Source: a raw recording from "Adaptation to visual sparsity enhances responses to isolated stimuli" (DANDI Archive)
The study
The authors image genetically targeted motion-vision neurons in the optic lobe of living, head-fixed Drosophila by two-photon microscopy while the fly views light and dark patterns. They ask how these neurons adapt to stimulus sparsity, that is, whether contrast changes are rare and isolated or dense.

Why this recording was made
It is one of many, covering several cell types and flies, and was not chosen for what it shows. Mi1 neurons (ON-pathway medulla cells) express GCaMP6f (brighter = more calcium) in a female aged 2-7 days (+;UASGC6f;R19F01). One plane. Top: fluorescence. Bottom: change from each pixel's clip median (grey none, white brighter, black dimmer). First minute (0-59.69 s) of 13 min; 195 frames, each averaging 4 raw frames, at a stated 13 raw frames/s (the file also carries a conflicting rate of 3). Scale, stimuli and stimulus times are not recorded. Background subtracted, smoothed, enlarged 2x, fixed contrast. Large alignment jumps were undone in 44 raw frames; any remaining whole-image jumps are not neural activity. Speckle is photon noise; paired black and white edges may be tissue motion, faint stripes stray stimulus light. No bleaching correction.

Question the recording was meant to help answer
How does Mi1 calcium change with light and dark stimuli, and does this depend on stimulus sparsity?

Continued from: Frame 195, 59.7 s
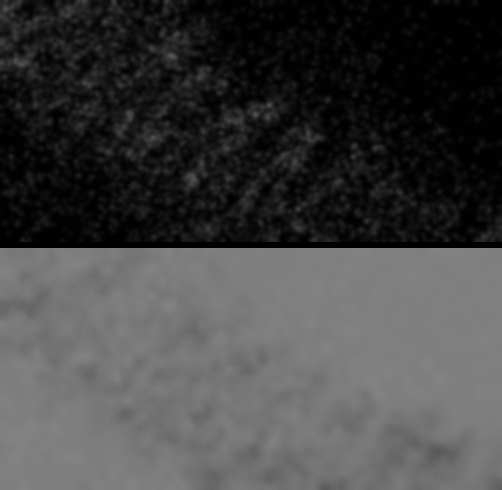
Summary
Mi1 neurons, roughly one per medulla column, report local brightening. From other work, light reduces L1's glutamate release, which relieves inhibition of Mi1 through GluClα, with a GABAergic contribution (PMC6845231), so that Mi1 depolarizes, takes in calcium and excites T4.

After patchy early activity (0-4 s), nearly all labelled columns rose together seven times on a 2.0 s cycle (peaks near 4.6, 6.5, 8.6, 10.6, 12.6, 14.6 and 16.6 s), each rising within one or two averaged frames and clearing over about a second. The array then went quiet (about 18-19 s).

From 19-20 s columns responded by region. Calcium swept from one end to the other at 28.0-29.2 s and in the opposite direction at 37.8-39.1 s, each crossing in about 1.2-1.3 s. Array-wide peaks still occurred at 48.3 and 55.4 s. Pauses near 32-36, 42-45, 51-52 and 58-59 s brought most neurites to a similar low level. The switch probably reflects full-field flicker giving way to patterned, partly moving stimuli, but that is inferred.

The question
This movie answers it only partly, and the sparsity half not at all. Mi1 calcium rises fast and repeatedly, together (14.5 s) or locally (28.0-29.2 and 37.8-39.1 s), and falls below its median between responses (13.8, 18.8 and 59.7 s). L3 lamina neurons of another fly in this study show the same 2 s cycle at nearly the same times but with opposite sign, and stay high during the first Mi1 pause. Lamina neurons depolarize in darkness, so the shared Mi1 rises probably mark full-field brightening and the first pause darkness. This fits an ON cell, but it is indirect, because this fly's own stimulus times are not recorded.

The second to seventh shared rises were similar when measured from the preceding trough, and strong responses continued after pauses, so no progressive adaptation shows. Sparse and dense periods cannot be identified, so unequal responses could reflect stimulus strength, size or position rather than adaptation.

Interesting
1. Mid-band neurites are about one and a half to two times brighter during a regional response (47.4 s) and an array-wide one (55.4 s) than in most flicker cycles (14.5 s). Because the 55.4 s peak also involved every column, surround inhibition from wide-field drive does not explain the difference by itself; brief, closely repeated flashes may drive Mi1 less, or contrast may differ. Confidence is moderate for the difference and low for its cause. Test by giving the same flash isolated and in trains, at several spot sizes.

2. One column cluster peaks or clears late, by roughly 0.1-0.2 s on average, in all seven shared cycles (for example 14.8-15.1 and 16.9-17.5 s). Its lag could come from its place in the visual scene or from longer drive. I am confident the lag repeats, but not of its cause. Test by mapping receptive fields, then giving simultaneous flashes.

3. Calcium falls lower during the 18.8 s pause than in the troughs between cycles. Calcium may carry over between rapid responses, or sustained darkness may deepen L1's inhibition. Confidence is good for the dip and low for mechanism. Test by varying flash intervals and dark duration while imaging voltage alongside calcium. Knocking down GluClα in Mi1 alone may be uninformative, because ON responses survive it (PMC6845231); blocking glutamatergic and GABAergic inhibition separately would be better.

